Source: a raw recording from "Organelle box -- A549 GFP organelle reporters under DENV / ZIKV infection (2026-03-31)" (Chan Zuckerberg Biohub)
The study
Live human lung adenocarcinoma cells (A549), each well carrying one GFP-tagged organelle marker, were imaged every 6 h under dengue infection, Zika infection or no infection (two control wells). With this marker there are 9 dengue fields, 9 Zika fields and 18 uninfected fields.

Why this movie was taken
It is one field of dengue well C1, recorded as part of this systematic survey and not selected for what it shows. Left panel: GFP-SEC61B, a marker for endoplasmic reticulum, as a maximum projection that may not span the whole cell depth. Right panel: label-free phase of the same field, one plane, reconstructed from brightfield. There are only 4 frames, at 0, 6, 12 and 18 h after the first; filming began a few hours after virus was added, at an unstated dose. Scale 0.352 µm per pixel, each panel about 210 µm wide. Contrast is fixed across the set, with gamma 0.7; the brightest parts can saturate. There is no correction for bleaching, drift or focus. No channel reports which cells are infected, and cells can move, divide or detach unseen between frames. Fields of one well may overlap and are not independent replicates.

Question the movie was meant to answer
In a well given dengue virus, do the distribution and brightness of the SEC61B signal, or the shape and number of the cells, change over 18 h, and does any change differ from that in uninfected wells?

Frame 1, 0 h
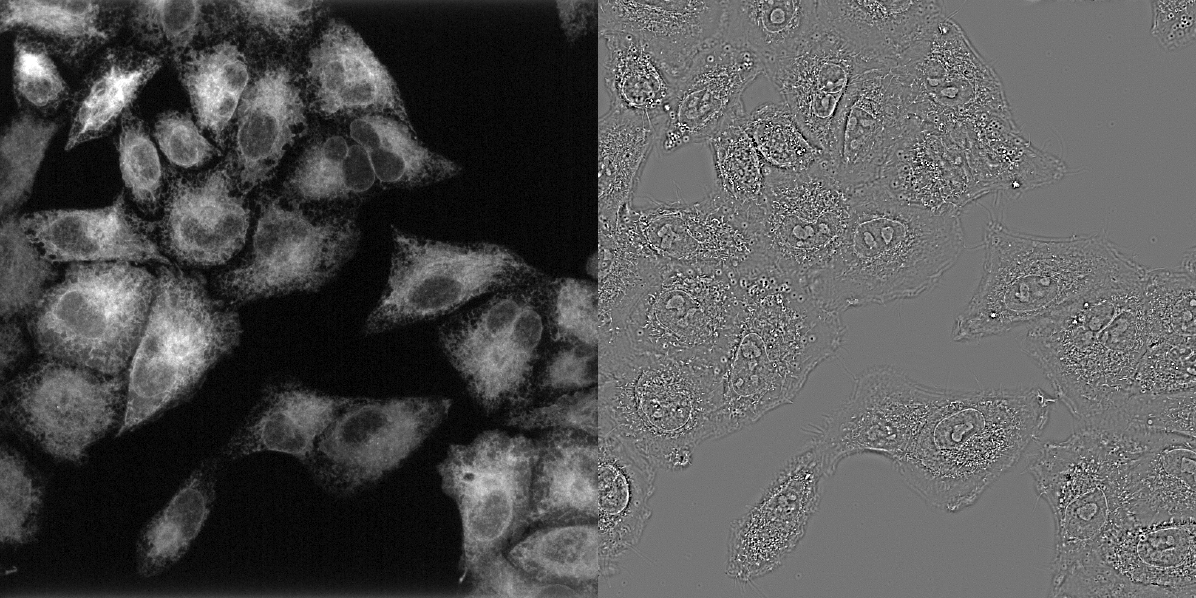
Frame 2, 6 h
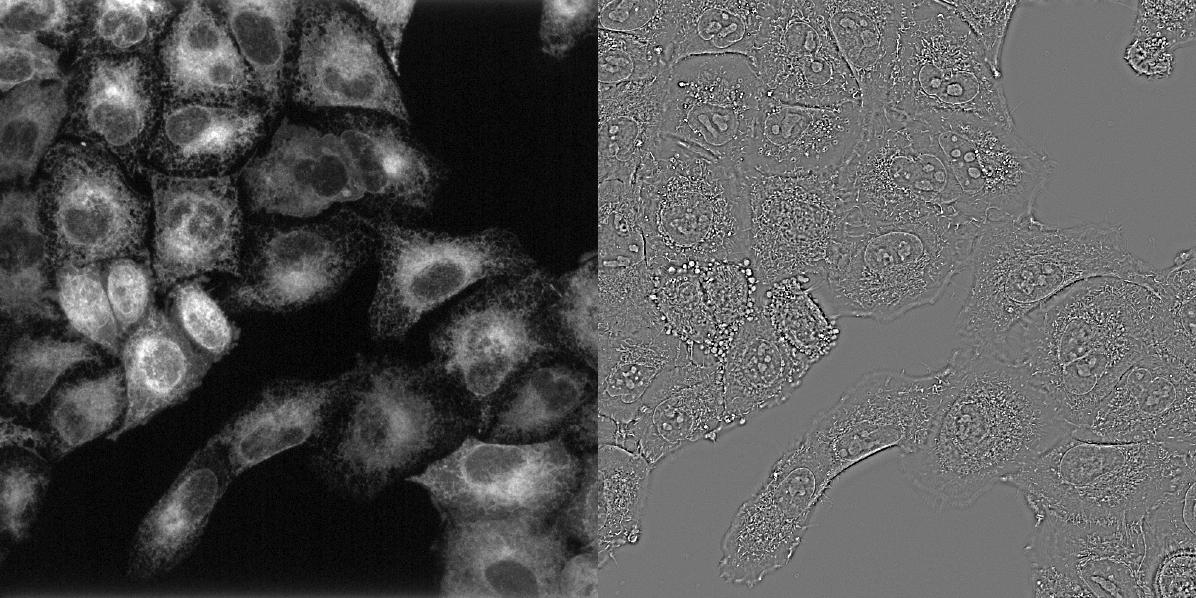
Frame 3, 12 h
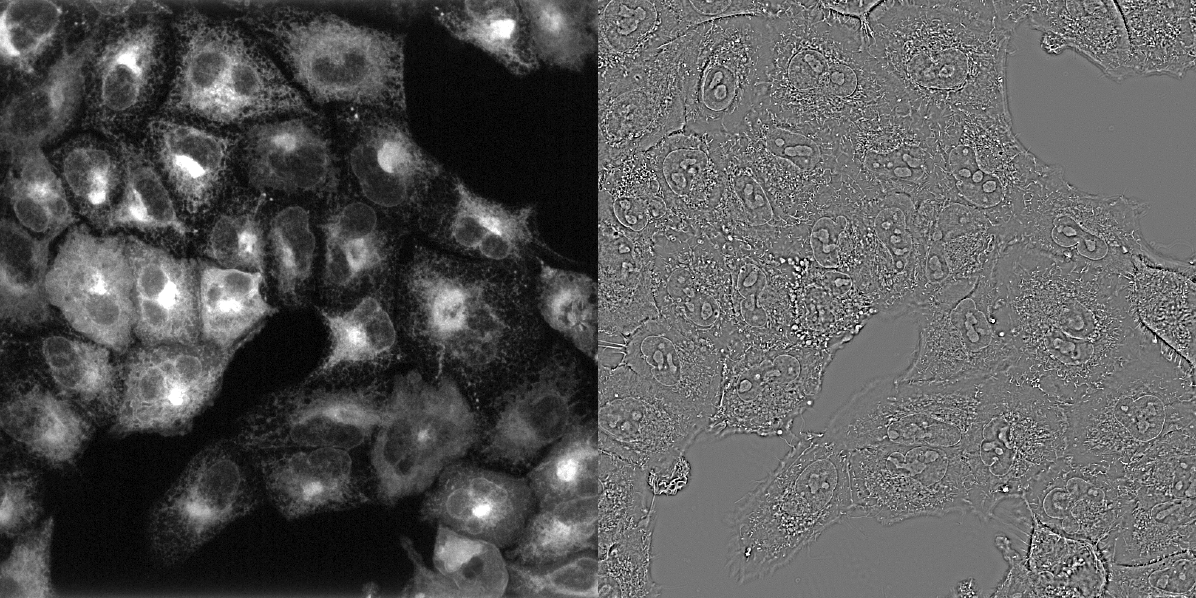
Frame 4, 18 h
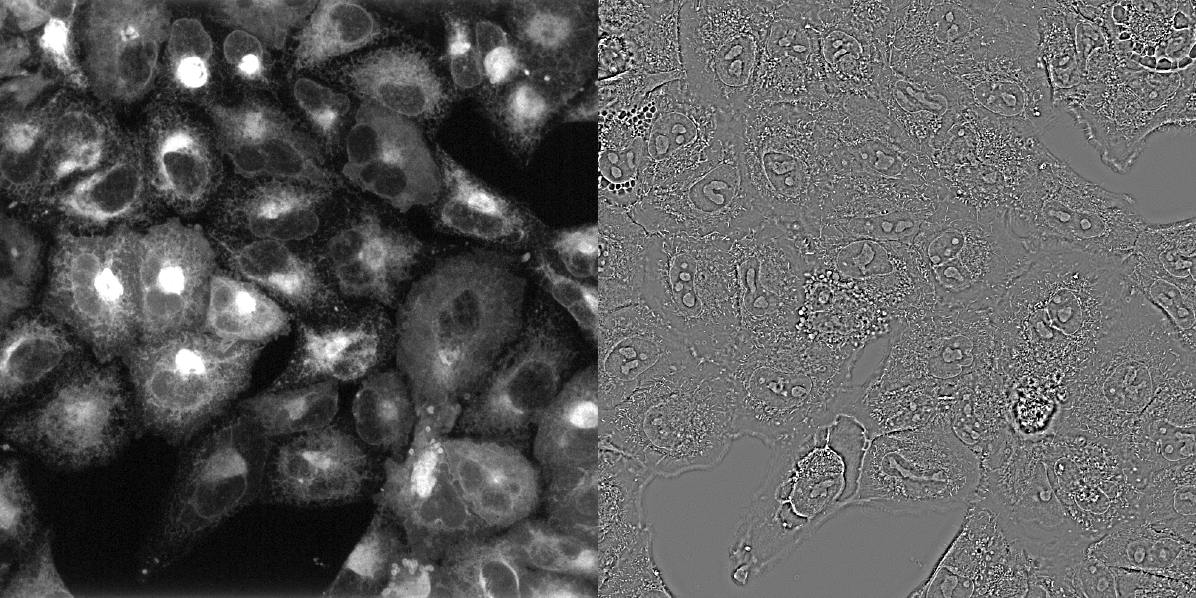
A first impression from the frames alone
Nuclei seem to become lobed or double-profiled as the ER mass forms beside them. At 6 h the four compact bright cells each appear to have one smooth oval or round nucleus. By 12 h at least two, perhaps three, show paired or deeply indented nuclear profiles with the SEC61B mass between or against them, and at 18 h two profiles still flank a saturated body. The notes left open whether membrane presses on the nucleus or fills an existing hollow; this sequence favours deformation arising together with the mass. Another inference is that daughters of a faulty mitosis have irregular nuclei that were hidden while the cells were compact and thick. The frames show the order but cannot separate these causes.

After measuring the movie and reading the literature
Notched nuclei beside dengue-associated ER mass, cause unproven
Four of four cells followed in a dengue-treated well show notched or two-part nuclei beside a bright clump of membrane, but such nuclei were also scored in about a third of uninfected cells and were no more common in infected cells that had a clump, so the clump is not shown to shape the nucleus.

What could not be tested comes first: whether three of the four nuclei were smooth at 6 h. Their ovals are whole-cell outlines, with ER projected over the nucleus. There is no DNA or lamin marker, no z-stack, and six hours between frames.

What is seen: two large cells at 0 h are replaced by four at 6 h, probably by division. At 12 h four of four show two dark profiles with a bright SEC61B body between or against them, and at 18 h four of four remain notched or paired in GFP. Blinded phase called only one of the four lobed. One of four, the lower cell, demonstrably goes from round to lobed. As all four masses grew between 12 and 18 h, hand-traced solidity rose in three and fell in one unreadable cell; the tracing biases part of that rise.

Could the projection make this? In part. At 0 h the lower cell's presumed parent looks double in GFP and single in phase. Phase rings at 12 h argue against projection as the whole cause.

Controls: masses appear in the infected fields opened and in neither uninfected field. Lobed nuclei do not respect that line. Blinded GFP scoring found 18 of 51 in uninfected fields at 18 h, 12 of 31 at 0 h, and 11 of 20 in this field before any mass, against 16 of 32 at 18 h. Among infected cells at 18 h, lobing was not commoner beside a mass: 6 of 13 with, 31 of 51 without, and no setting of threshold or radius changed this.

Against my reading: infected fields did score more lobed nuclei at 18 h, 37 of 64 vs 18 of 51 (p=0.024), as did blinded phase, 23 of 62 vs 5 of 32 (p=0.035), and DENV_2 rose from 8 of 21 to 21 of 32 (p=0.09). The fields share one dengue well, DENV_2 became much denser, pooled change over time gives p=0.32, and a second scoring round gave uninfected cells 12 of 25. An infection or crowding effect stays open.

The best account, inferred at about 60%, is a common A549 nuclear irregularity with the ER mass lying in or beside the hollow. This covers the cells counted here, not dengue infection generally. Perinuclear ER concentration by flaviviruses is published (PMC10754076), and a perinuclear vimentin route to misshapen A549 nuclei exists (PMC11647624). What would be new, a dengue ER mass that reshapes nuclei, is not shown. The record has no paper.

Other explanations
1. Mass, or a centrosome/vimentin cage with it, indents the nucleus. About 15%. For: apposition in 4 of 4; lower cell's order; infected excess. Against: no mass-lobing link within infected fields; solidity rose in 3 of 4 as masses grew. Direct test (3D lamin/DNA with SEC61B, short interval) cannot be run here.
2. Infection or crowding raises nuclear lobing independently of the mass. About 12%. For: 37/64 vs 18/51, DENV_2 rise. Against: DENV_1 flat, 11/20 to 16/32; pooled time change p=0.32. DENV_2 also became far denser, so crowding is confounded.
3. Faulty mitosis gave binucleate or irregular daughters. About 8%. For: two cells become four between 0 and 6 h (inferred); bright septum between middle-cell lobes at 12 h. Against: continuous outline in phase at 18 h in 2 of 4 (left, lower).
4. Projection alone splits the dark profile. About 5% as sole cause. For: 0 h parent double in GFP, single in phase. Against: separate rings or a notched outline also in phase at 12 h.

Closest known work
Nearest for the mass, PMC10754076 (opened, passages): flavivirus concentrates ER into perinuclear main replication compartments, live. Same: juxtanuclear ER body. Differs: nuclear shape not addressed in the passages read.
Nearest for the notch, PMC11647624 (opened, passages): vimentin accumulates at nuclear concavities (MDA-MB-231) and is needed for TGFβ-induced dysmorphia in A549. Same: A549, perinuclear structure with a misshapen nucleus. Differs: no virus, vimentin not ER.
PMC13288479 (opened, passages): WNV/Zika replication vesicles gather at the MTOC on one side of the nucleus in A549; no shape effect in passages.
PMC13517270 (opened, passages): Zika compartment beside the nucleus; same limit.
PMC8699624 (opened by keyword only): no match for nuclear-shape words.
PMC10308086 (opened, passages): nuclei round just after mitosis, then deformed as cells spread.
PMC12968617 and PMC9640912: abstracts' openings only.
Left as new: at most an untested dengue link between ER mass and nuclear lobing; not found in the passages read.

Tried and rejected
Unblinded GFP count (33/80 infected vs 19/59 uninfected, p=0.29): superseded by the blinded count, which gave a larger infected excess, against my reading.
Blinded phase: 54 of 160 unscorable, 23 of them in one uninfected field; agrees with blinded GFP in 67 of 92 jointly scored nuclei, so scoring error is substantial.
Second blinded round: the 18 h uninfected subset scored 12/25, higher than 18/51 in the first round, showing drift or sampling noise. Crops were partly recognisable, so blinding is imperfect.
6 h solidity of the three compact cells: not measurable. ZIKV_5 not counted. Mass areas come from gamma-corrected, saturating data; direction only.

